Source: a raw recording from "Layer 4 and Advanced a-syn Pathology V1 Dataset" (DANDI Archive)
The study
Alpha-synuclein preformed fibrils, which seed Lewy-like aggregates, were injected into mouse primary visual cortex (V1), and neuronal calcium was imaged there in vivo months later.

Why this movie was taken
It is one of many runs, collected to follow layer 4 activity 3-6 months after injection; another mouse line covers a later stage. Nobody chose it for what it shows. Live Scnn1a-Cre:GCaMP8s mouse 1152, 5 months after injection; whether it got fibrils or was a control is not stated. Two-photon imaging of GCaMP8s, mainly in layer 4 excitatory neurons; it brightens when they fire and does not label aggregates. The run is labelled DG, read as drifting gratings; stimulus times are not stored. Left: fluorescence, fixed contrast. Right: dF/F in the same field against each pixel's 30th percentile in the clip, 0% black to +97% white; fine speckle is noise, embossed edges are tissue motion. Excerpt of raw frames 360-959 of 1500, at 10 Hz, 4 averaged per movie frame (0.4 s), 0-59.6 s; clip time zero is not run or stimulus onset. Rigidly aligned (shifts up to 5 px), smoothed; bleaching not corrected. Scale not recorded; orientation may be rotated or mirrored.

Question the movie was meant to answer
Which cells, if any, change in calcium signal during a visual stimulation run, when, and how are any changes distributed across the field and between cells?

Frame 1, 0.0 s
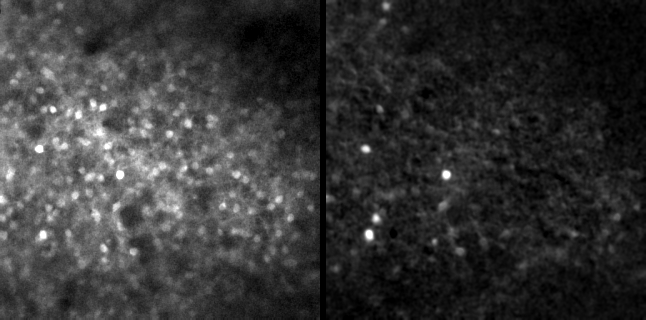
Layer 4 excitatory neurons in mouse V1 are packed here as small, round GCaMP8s-filled somata, set in a glowing mesh of their own dendrites and axons. Dark gaps among them are probably blood vessels, and the dim corner may lie under a vessel or hold fewer labelled cells. In other work, these neurons receive visual input from the thalamus, amplify it through connections with one another, pass it mainly to layer 2/3, and are restrained by local inhibition. Spikes open voltage-gated calcium channels; the calcium binds GCaMP8s, which brightens quickly and fades over some hundreds of milliseconds, so each 0.4 s frame pools spikes. The run, probably drifting gratings, tests which cells respond and whether they do so together. Seeded alpha-synuclein could alter that balance, but this mouse's treatment is unknown.

At this moment strong activity is sparse. Four somata stand far above their own baselines, two of them close neighbours, and a few others are weakly raised. Most cells rise no more than the neuropil, which sits about 11% above its baseline across the field. Many somata that look bright in raw fluorescence show little dF/F, so their brightness probably reflects indicator level or resting calcium rather than a current burst. Without stimulus times, these four could be visually driven or spontaneously active.

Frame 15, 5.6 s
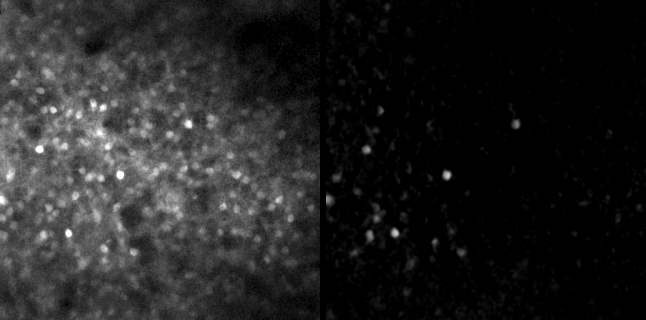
Activity passes between individual layer 4 neurons instead of spreading as a wave. The close pair active at the start fades over several seconds. A cell beside them, at or below its baseline at first, rises weakly at 2.0-2.8 s, drops back at 3.2 s and climbs to a strong peak at 5.2 s. A distant neuron, silent through 3.2 s, jumps at 3.6 s, with its proximal dendrites probably lighting with the soma, then declines by 5.6 s. Such an abrupt rise fits a spike burst, and the slower fall fits calcium clearance, indicator decay and perhaps tapering firing.

The central neuron stays high for about 5 s, longer than GCaMP8s decay alone should allow, so it is probably still firing or holding raised calcium. Another early cell dips by 1.2 s and then leaps at 3.2 s, almost doubling its starting signal, which points to a new burst. Different tuning or spontaneous firing could explain this staggered timing; neighbours trading places does not show inhibition. The neuropil is raised field-wide at 2.0-4.0 s and back at baseline by 5.6 s, but such flicker is not clear network silencing.

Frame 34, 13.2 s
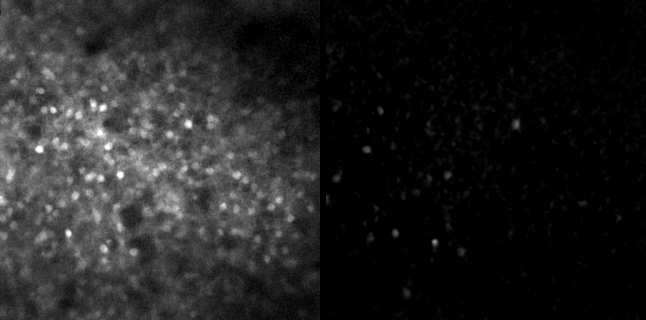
The same few layer 4 neurons keep firing in separate bouts, and their peaks do not line up. The distant neuron that was declining at 5.6 s climbs again by 6.8 s, then falls to a lower level that outlasts indicator decay, so occasional spiking probably continues. The central neuron ends its long high phase between 6.8 and 8.0 s and recovers only partly at 10.8 s. Another early cell nearly fades by 9.6 s, rebounds through 12.0 s and weakens again. The neuron beside the early pair is the strongest of the interval, with peaks at 7.2 and 11.6 s. By 13.2 s nearly all are low, with one small soma now the strongest.

From 11.2 to 12.4 s the neuropil is about 10% up across most of the field, and it is at baseline again by 12.8 s. Most somata rise with it by a similar amount and stay in focus, so depth movement is unlikely to be its main cause; shared input or arousal could briefly load many processes with calcium, although a change in excitation or light collection could look similar. Repeated bouts could follow changing gratings or be spontaneous; no common rhythm shows yet.

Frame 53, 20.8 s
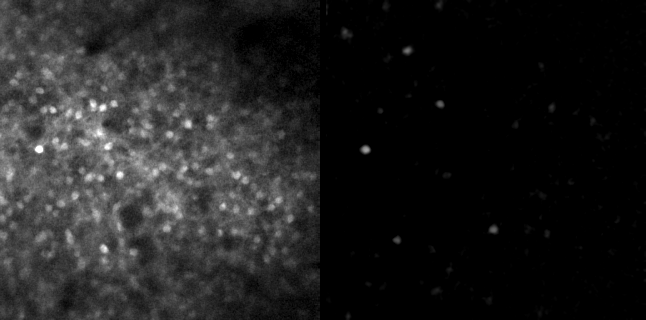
Layer 4's background flickers, and a largely new set of neurons then fires. Through 15.6 s only weak remnants of earlier bouts remain. The neuropil lifts about 10% at 16.8 s, falls back at 17.2 s, and lifts again at 19.6-20.0 s before reaching baseline at 20.8 s. These are separate brief lifts, not one long rise. Most somata lift too and stay in focus, which favours shared input, arousal or a light change over a depth shift. In layer 2/3 of mouse V1, neuropil calcium does rise coherently across at least 200 µm and follows moving gratings (PMC5519560).

The small soma that led at 13.2 s has another bout at 16.0-18.0 s and falls silent by 20 s. New somata join at different times: the neuron nearest the dark vessel from about 18 s, several more by 19.6 s, and five stand out at 20.4 s and still at 20.8 s, after the neuropil falls, so their calcium is not just neuropil contamination. The strongest was modestly raised until 15.6 s, faded by 18.4 s, then jumped at 20.4 s, which points to renewed spiking. The five are scattered, as expected if similarly tuned neurons intermingle in mouse V1; a new grating could have recruited them, but so could spontaneous activity.

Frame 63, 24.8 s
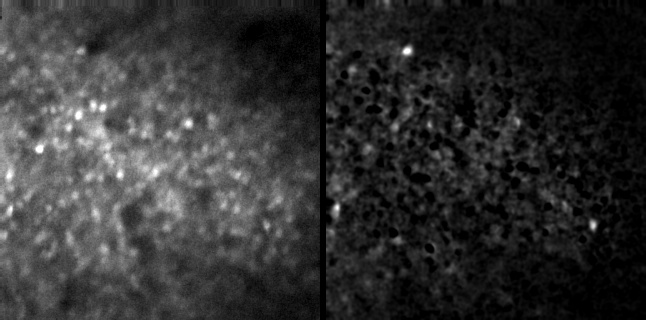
The scattered group of layer 4 neurons winds down, and then the tissue itself moves. The strongest of the five fades stepwise from 20.8 to 22.8 s, and most of the others fall to near background. This is slower than indicator decay alone should allow, so firing probably tapers. The neuron nearest the dark vessel stays modestly raised through 24.0 s. Two or three neurons on the far side rise weakly by then, as the neuropil begins to lift.

At 24.4 s many somata blur or vanish from the raw fluorescence, and by 24.8 s dark holes fill a raised mesh of neuropil. About a third of somata drop below baseline while the mesh rises. Simultaneous silencing would not blur them; a depth shift would carry somata out of the focal plane and neuropil into their places. The mouse probably moved, which may also bring arousal.

In the same step at 24.4 s the neuron by the vessel jumps from about 30 to 80% dF/F and stays there, and by 24.8 s an edge cell and a far-side cell light too. Displacement could have brought these cells into better focus, so a burst cannot yet be told from movement.

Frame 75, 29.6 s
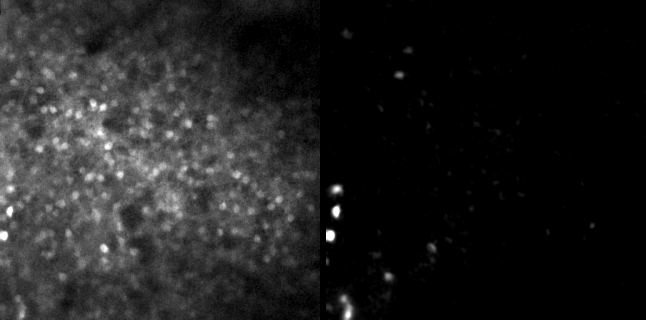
The tissue settles back into focus, and a tight cluster of layer 4 neurons fires persistently at the field's edge. Most somata are sharp again by 25.6 s, which supports a brief depth shift at 24.4-25.2 s. Three neighbours at the edge, one of them already bright at 24.8 s, are strongly raised from 25.2 s and stay so through 29.6 s. That far outlasts indicator decay, so they probably keep spiking. The least bright dips by 27-28 s and recovers, suggesting renewed firing; the other two reach the display ceiling, which hides such changes. Three more cells on the same side rise with them at about half that strength, two of them until 29.6 s, so local shared input or connections are plausible, though chance is possible. Arousal with the movement or a new grating could have started them.

Cells far from the cluster light at the same time: a far-side neuron reaches the ceiling at 25.2 s and fades by 29.6 s, and the neuron by the vessel declines over about 2 s in sharp focus, so both probably fired. In the corner, a soma beside one of the cells raised since 25.2 s ignites at 28.4-28.8 s, making a bright pair. The neuropil lift at 28.8 s carries embossed edges but most somata brighten with it, so motion is not its only cause; by 29.6 s it is gone and the pair remains.

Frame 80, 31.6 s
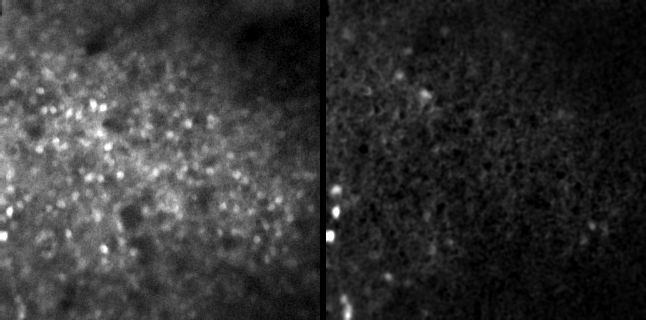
Layer 4 keeps its edge cluster firing while the background rises again and one new neuron joins. The three edge cells stay strongly raised, now for about 6 s, so continued spiking remains the likeliest cause; the least bright one weakens by about a quarter, while the other two are still too bright to grade. The corner pair also persists, only a little dimmer. Sustained drive or local recurrent excitation could hold them up, but calcium imaging cannot tell which, or link this to alpha-synuclein.

A soma that was quiet at 29.6 s brightens by 30.4 s and strengthens through 31.6 s, with a weaker patch beside it that may be a neighbour or dendrites. Its gradual rise suggests accumulating spikes. Meanwhile, a nearby active cell fades by 30.8 s and afterwards brightens only with the mesh around it, so its firing has probably slowed.

The background lift starts on the far side, eases, then covers most of the field. By 31.6 s a few dark soma-sized holes dot the mesh, so there is a slight depth shift, but most somata brighten and almost none darken. Shared input, arousal or a light change therefore probably adds to it.

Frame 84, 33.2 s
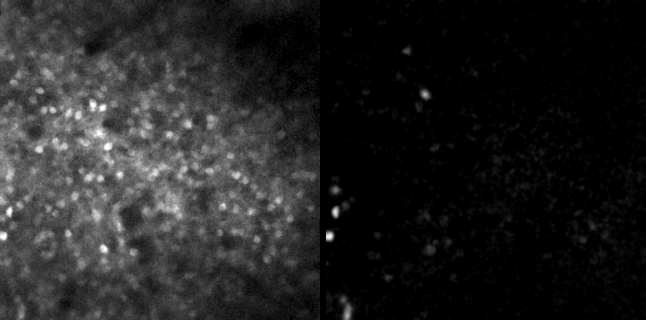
Layer 4 loses its widespread background signal while a few neurons stay active. The neuropil peaks at 32.0 s with dark soma-sized holes in it, falls sharply by 32.4 s, and is nearly gone by 33.2 s. The holes disappear with it, which fits refocusing, but most somata had brightened along with the mesh, so the end of a shared input or arousal probably adds to the drop.

The recently recruited soma strengthens to its peak at 32.4 s, just as the mesh collapses, and then weakens, so its calcium does not simply follow the background; it probably fires a last burst and tapers. As the mesh clears, the weaker patch beside it takes on a soma-like outline, making an adjacent cell likelier than dendrites. A neuron farther along that side stays modestly raised, while the one between them fades. The far-side neuron that fired at 25 s brightens again briefly at 32.0 s and then subsides.

The edge trio is now about 8 s into its raised phase. Its least bright cell clearly declines by 33.2 s, whereas the other two only begin to fall and the corner pair persists, so sustained drive is not ending uniformly.

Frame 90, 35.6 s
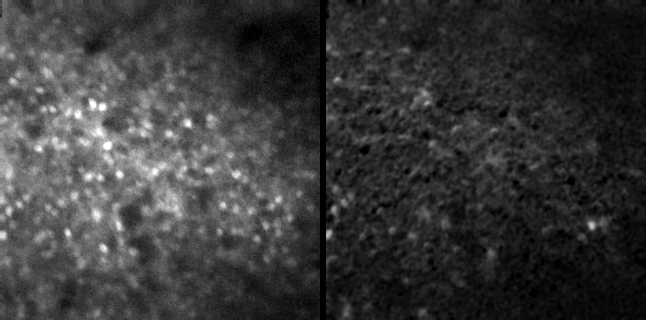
Layer 4 activity shifts from the edge cluster to neurons on the opposite side of the field. The two brightest edge cells, raised for over 8 s, fall through 33.6-34.4 s, one to a weak signal by 35.2 s and the other to about half its peak, as the corner pair also dims. This fits sustained firing stopping or slowing, followed by calcium clearance.

One far-side soma rises weakly at 33.6 s and two neighbours join by 34.0 s. One of these, the neuron that also fired at 25 and 32 s, becomes strongest and stays high through 35.6 s. A new grating favouring different cells could explain the exchange, but this neuron rose together with the edge cells at 25 s, so the two sides do not simply alternate; nor does it show one group inhibiting the other. Another neuron peaks around 34.8-35.2 s, while the soma recruited near 30.4 s keeps fading.

The neuropil lifts at 34.0 s and again from 34.8 s, strongly by 35.2 s. By 35.6 s embossed edges and dark soma-sized holes show renewed tissue movement, so the latest cell changes are uncertain; the edge cells brighten then only as much as the mesh around them. The far-side onset precedes the clearest displacement, making firing likelier there.

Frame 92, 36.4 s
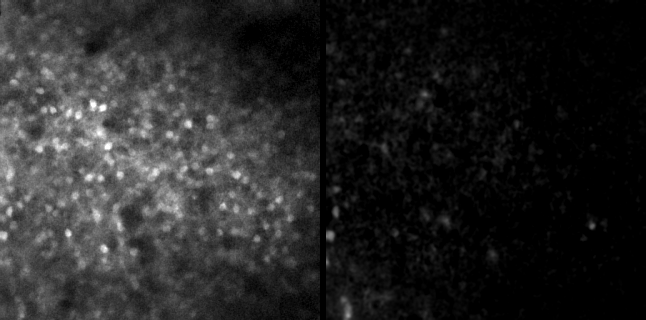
Layer 4 comes back into focus and shows only sparse firing once a large background lift ends. At 36.0 s dark soma-sized holes multiply across a raised neuropil mesh and many somata blur. By 36.4 s the somata are sharp, the holes have gone and neuropil dF/F is close to zero, even black on the far side. Losing the holes in one 0.4 s step shows the tissue settling. Yet most somata had also been brighter at 36.0 s and few darker, so displacement alone does not explain the lift; shared input, arousal or a light change probably ended at the same time.

The edge cells remain modestly raised once the tissue is sharp, at about the level they held before the movement, so low-rate spiking probably sustains them. The corner pair stands out again, suggesting its earlier dimming did not end its activity. The strongest far-side neuron has faded to a modest signal and its neighbour is nearly gone, so that bout is probably winding down.

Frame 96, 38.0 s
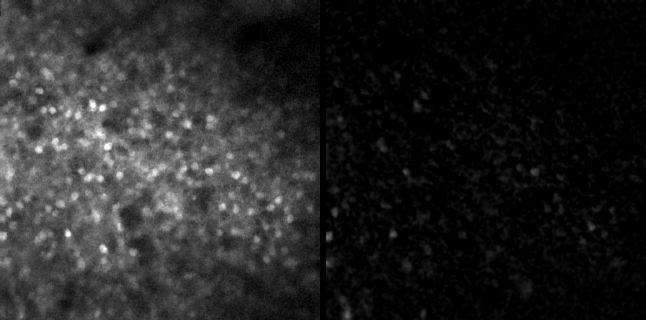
Layer 4 enters one of its quietest spells so far, with only a few neurons weakly active. The tissue stays in focus and somata remain sharp, so the low dF/F probably reflects little firing rather than cells leaving the plane. The faint neuropil signal left at 36.4 s is nearly gone by 36.8 s; later lifts are small and uneven.

The edge cells and corner pair fade over the interval but remain visible at 38.0 s. This slow decline fits tapering spikes more than a single stop followed by indicator decay. The strongest far-side neuron falls to near background by 37.2 s, so its bout has largely ended.

Nearer the centre, one soma brightens by 37.2 s, holds at 37.6 s and then weakens, probably after a short burst. Two close neighbours stay faintly raised, and another cell strengthens slightly by 38.0 s. A gap between gratings, a poorly matched grating or a spontaneous lull could each explain the quiet.

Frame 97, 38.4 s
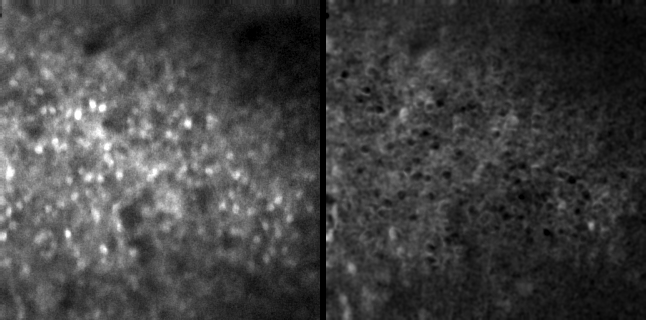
Layer 4's quiet spell is broken within one 0.4 s step by a field-wide rise in fluorescence, the largest of the clip so far. The neuropil climbs by about 20% where the field was nearly black at 38.0 s, and about nine in ten somata brighten with it, mostly by less than the mesh. Dark soma-sized holes also open, so the tissue has shifted a little, as at 24.8 and 36.0 s. But at 24.8 s a third of the somata lost light as the mesh gained it, whereas here almost none do. A depth shift alone would therefore be a poor explanation. The mouse probably moved, and arousal or shared input may have loaded many processes with calcium at once; a change in excitation or light collection could add to it.

Few single cells stand out above this lift. One soma beside the central bright group strengthens in both raw fluorescence and dF/F, so it may have fired or simply come into better focus. A far-side neuron and the corner pair, already faintly raised, also stay visible, so some ongoing activity may persist there.

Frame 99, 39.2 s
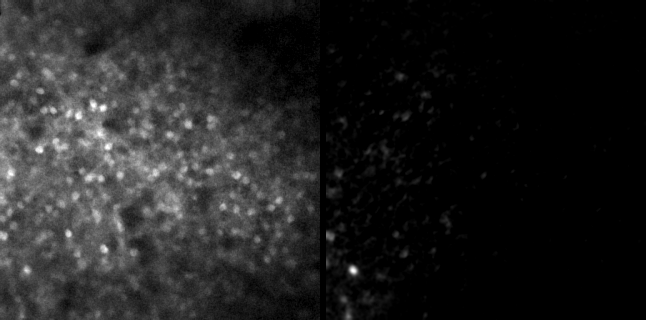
One layer 4 neuron near the corner pair fires strongly as the field-wide lift ends. Its soma is only faintly raised at 38.4 s, jumps close to the display ceiling by 38.8 s and remains the strongest cell at 39.2 s. It also brightens in raw fluorescence and outlasts the displacement, so a spike burst, perhaps with continued firing, is far likelier than motion. The onset follows the probable movement by one step; arousal, a new grating or chance could explain that timing.

The neuropil mesh falls by about half at 38.8 s, most on the far side, while dark soma-sized holes persist or even spread. It is gone almost everywhere by 39.2 s as somata sharpen. The light thus drops before the tissue refocuses, which suggests that displacement made the holes but not most of the lift; a fading shared input or arousal signal fits better. The soma beside the central bright group is still raised at 38.8 s and weakens as the tissue refocuses, so its brightening may have been displacement, though a short burst remains possible. The corner pair stays weakly raised, and the far-side neuron falls to baseline.

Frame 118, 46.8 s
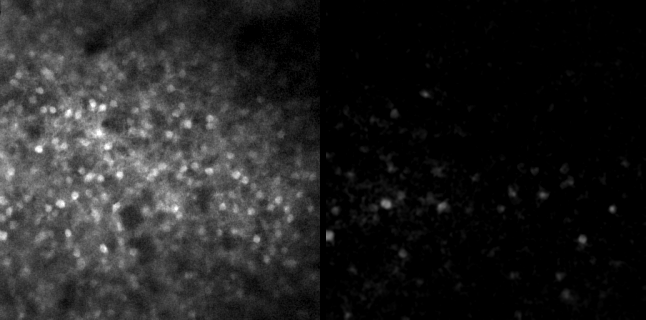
Layer 4 passes activity through a series of small groups, ending with more neurons weakly active at once. The neuron near the corner pair is still clearly raised at 41.6 s, then fades unevenly and is nearly gone by 46.8 s. That decline is too slow for indicator decay alone, so its firing probably tapers.

From 42.0 s the neuropil lifts field-wide and a few scattered cells join. Three neighbouring somata then take turns. One leads at 42.4 s; two touching cells beside it, inconspicuous at 41.6 s, light strongly by 43.2 s as the first drops; and the first returns as they fade, becoming one of the brightest cells by 46.8 s. One of the touching cells belonged to the close pair active at the start of the clip. Different tuning or timing of shared input could give this order, which does not show inhibition.

Most somata stay sharp and brighten with the lift, so shared input, arousal or a light change is more plausible than a focus change. The lift is gone by 44.0 s, but the touching pair stays weakly raised, supporting real spiking. On the far side, two neurons brighten by 45.6 s and then weaken as another strengthens. A new grating could recruit this mixed group, but so could spontaneous activity.

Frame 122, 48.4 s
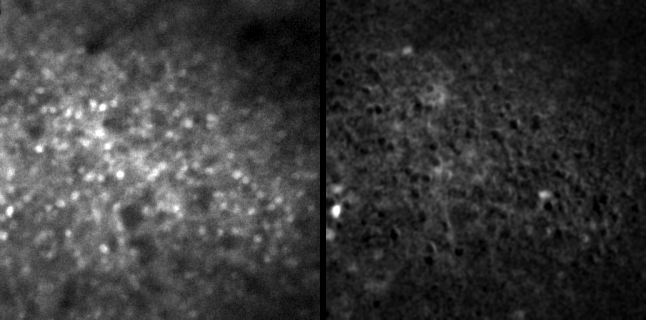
One layer 4 neuron at the field's edge fires abruptly as the earlier mixed group ends and the tissue shifts. The edge soma, the middle cell of the trio that fired at 25-34 s, is inconspicuous at 47.6 s, nears the dF/F ceiling by 48.0 s and stays there at 48.4 s. It also brightens sharply in raw fluorescence before the strongest displacement, so a spike burst is the likeliest cause, though the movement could add to it. One close neighbour was already raised and another strengthens by 48.4 s, perhaps through local shared input.

The soma that led at 46.8 s holds through 47.2 s, weakens at 47.6 s and is lost by 48.4 s. Its firing probably tapers, but dark holes beside it from 47.6 s suggest that displacement speeds the loss. A far-side neuron remains raised.

The neuropil rises slightly, dips, then lifts field-wide by 48.4 s as soma-sized holes multiply. The holes show a slight depth shift, but about three-quarters of somata brighten with the mesh, so shared input, arousal or a light change probably contributes; the parts cannot be separated here.

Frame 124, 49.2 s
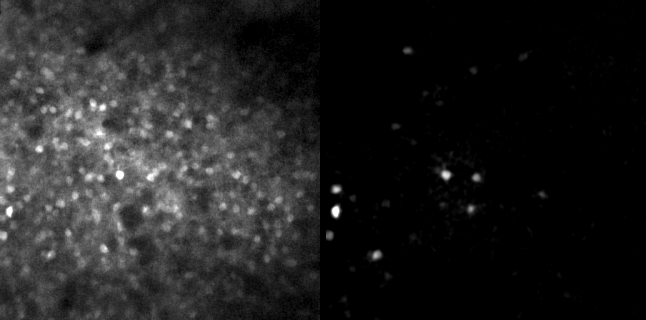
Layer 4 recruits a scattered group of neurons as the tissue returns to focus, and some of them are old participants. At 48.8 s a central soma, its neighbour and a cell nearer the edge jump well above baseline, with a fourth soma weaker. The central soma is the one that stayed high for the first 5 s of the clip, and the cell nearer the edge fired at 25-27 s. Refocusing alone should only restore their usual brightness, so spiking is the likeliest cause. The central soma already looks brighter in raw fluorescence at 48.4 s, when displacement blurred its signal. Thin processes fan from it at 48.8 s and fade markedly by 49.2 s. They are probably its proximal dendrites, filled with calcium by back-propagating spikes and clearing faster than the soma. By 49.2 s its neighbour and the cell nearer the edge are dimmer, as expected after a burst, while the central soma and the fourth hold.

The edge soma stays at the display ceiling, and one neighbour doubles to a strong signal at 48.8 s, so this local group is active beyond the movement. The far-side neuron fades. Neuropil is nearly gone at 48.8 s although some displacement persists, and at or below baseline by 49.2 s. Loss of light and refocusing thus do not run in step. A new grating, arousal or spontaneous activity could have recruited this group.

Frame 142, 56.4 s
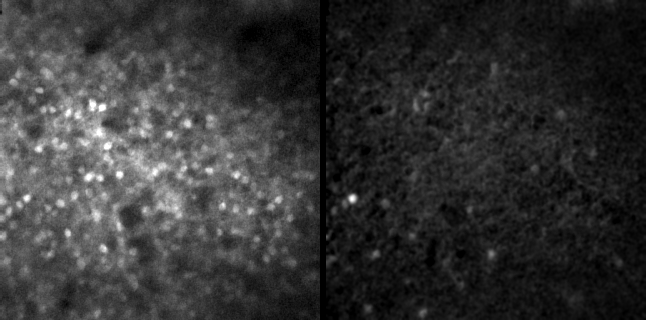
Layer 4 hands strong activity from one edge neuron to its neighbours while the scattered group winds down. The edge soma that fired at 48.0 s stays strong through 52.4 s, about halves by 52.8-53.2 s and is nearly lost by 56.4 s. A close neighbour, only faint at 50.4 s, comes near the ceiling by 51.2 s and remains the strongest cell to the end. About 5 s at this level implies continued spiking. A soma between them joins by 52.8 s, holds for about 2.5 s and then fades. The first two overlap for over a second, so shared local input or different tuning could explain the sequence, but it does not prove one cell drove another.

The central soma fades within about 2 s, whereas the fourth member of its group holds through 52.8 s, so their firing probably stops at different times. Another soma, the one recruited near 30.4 s, peaks again at 51-52 s and declines, while one below the central group strengthens by about 55 s.

The neuropil rises and falls repeatedly. At 56.4 s it lifts again with most somata brightening and staying sharp, so shared input, arousal or a light change is more plausible than movement.

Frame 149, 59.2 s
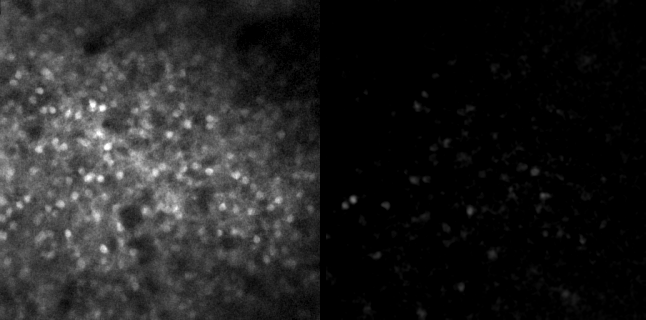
Layer 4's last strong bout winds down, leaving many neurons only weakly raised. The edge neuron that had stayed near the ceiling since about 51 s dims from 56.8 s and is modest by 59.2 s. It falls over about 2 s, so its firing probably tapers before calcium clears. A touching neighbour, faint at 57.2 s and fainter at 58.0 s, recovers a little by 58.8 s, suggesting a few new spikes; with the leader faded, the two look closer in strength at the end.

Other cells keep separate timing. A soma below the central group appears at 56.8 s and weakens from 57.6 s, as after a short burst. A far-side neuron is faint at 57.6 s, stands out by 58.4 s and persists, suggesting a little spiking.

The neuropil lift is already mostly gone at 56.8 s, when embossed streaks show a small tissue movement, so the two do not coincide. It lifts again at 58.8 s with the somata sharp and vanishes by 59.2 s, which fits brief shared input or a light change better than displacement. The many faint somata left could be firing slightly or simply be in sharper focus than at their baseline.

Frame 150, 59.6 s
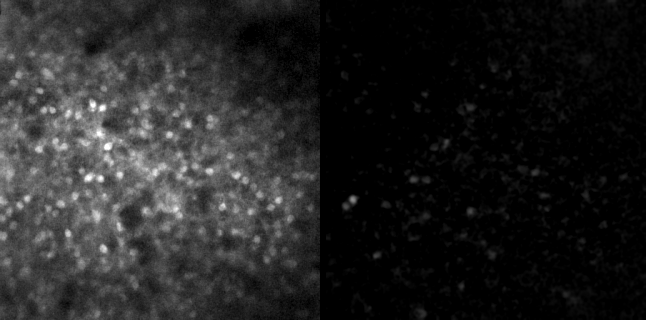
Layer 4 ends the clip near its resting level, with little change over this last step. The touching edge neurons remain the most clearly raised cells, one holding its signal while the other dims slightly, so a little firing or residual calcium probably persists there. The far-side neuron weakens a little, and a few scattered somata, including a close pair and one below the central group, stay faintly raised. Faint mesh returns on the far side while somata stay sharp, a change no larger than earlier flicker.

Across the minute, small, shifting sets of neurons carried the strong signals, some for one brief burst and others for several seconds, with neighbours sometimes active together and sometimes in turn, and several cells returning after long silences. The lift at 24.8 s came largely with tissue displacement; in most others the somata brightened with the mesh, so movement alone does not explain them. Without stimulus times or treatment, this patchy activity cannot be assigned to grating tuning, spontaneous firing or alpha-synuclein.

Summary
Layer 4 excitatory neurons in V1 receive thalamic input, amplify it through connections with one another and are restrained by local inhibition. GCaMP8s reports their spiking as calcium rises. Over this minute, small, changing sets of neurons carried the strong signals while most cells stayed near baseline. Four somata led at 0 s, and a few cells fired in separate, unaligned bouts until about 13 s. A scattered group of five peaked at 20.4 s. A neuron by a vessel, a far-side neuron and a tight edge trio lit at 24.4-25.2 s; the trio stayed up for about 8 s (to 34 s), followed by far-side neurons, and a quiet spell came near 38 s. Single cells and small groups took over at 38.8, 43.2, 48.0 and 48.8 s, and an edge neuron stayed near the ceiling from about 51 to 56.4 s. By 59.6 s only weak signals remained. Several cells returned after long silences. Brief field-wide lifts recurred throughout. The one at 24.4-25.2 s is largely displacement, with a third of the somata losing light. In the larger ones (36.0, 38.4, 48.4 s) holes show some movement, but most somata brighten with the mesh, so shared input, arousal or a light change probably contributes.

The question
The movie answers this partly. It shows clearly that a sparse minority of neurons change, each with its own timing: the four at 0 s, the edge trio at 29.6 s, and one dominant edge cell at 48.4 s. Active cells are sometimes scattered (20.8 s) and sometimes neighbours (29.6 s), which fire together or in turn, and the sets reuse cells: the central neuron of 0-6 s leads again at 48.8 s. No travelling wave appears, and the field is nearly quiet at 38.0 and 59.6 s. Field-wide lifts are common, but whether they are neural is unclear: at 38.4 s nine in ten somata brighten, and the lift halves at 38.8 s before the tissue refocuses, which argues against movement alone but not against a change in light. Visual responses cannot be separated from spontaneous firing without stimulus times. A spontaneous run from the same mouse, in what looks like the same field, shows similar sparse bouts of 5 s or more and equally large lifts, so neither needs gratings. Tuning and any alpha-synuclein effect cannot be judged.

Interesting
1. The edge trio returns with a different order: all three rise by 25.2 s, but at 48.0 s the middle cell leads, a second becomes strong at 48.8 s and the third stays modest. They could share input or connections. I am confident the site recurs, but unsure they form an ensemble, since a far-side neuron also lit at 25.2 s. Correlations across the whole run and targeted optogenetic stimulation would test this.

2. Some neurons stay raised for 5-8 s, far beyond indicator decay. Long drive, recurrent excitation or impaired calcium handling could cause this. Prolonged elevation is fairly certain, its cause is not, and such bouts also occur in this mouse's spontaneous run. Stimulus timing, cell-attached recording and comparison of fibril-injected and control mice, with aggregates mapped afterwards, would help.

3. Strong firing sometimes begins near tissue movement (24.4-25.2, 38.4-38.8, 48.0-48.8 s), and field-wide lifts often accompany it. Arousal might recruit these cells and the neuropil, but chance, a new grating, displacement or a light change could explain it; my confidence is low. In somatosensory cortex, mice seeded with fibrils in the striatum responded more strongly at whisking onset (PMC8643497), so this link is worth testing. Running and pupil records, with a calcium-independent reference fluorophore, would separate these.

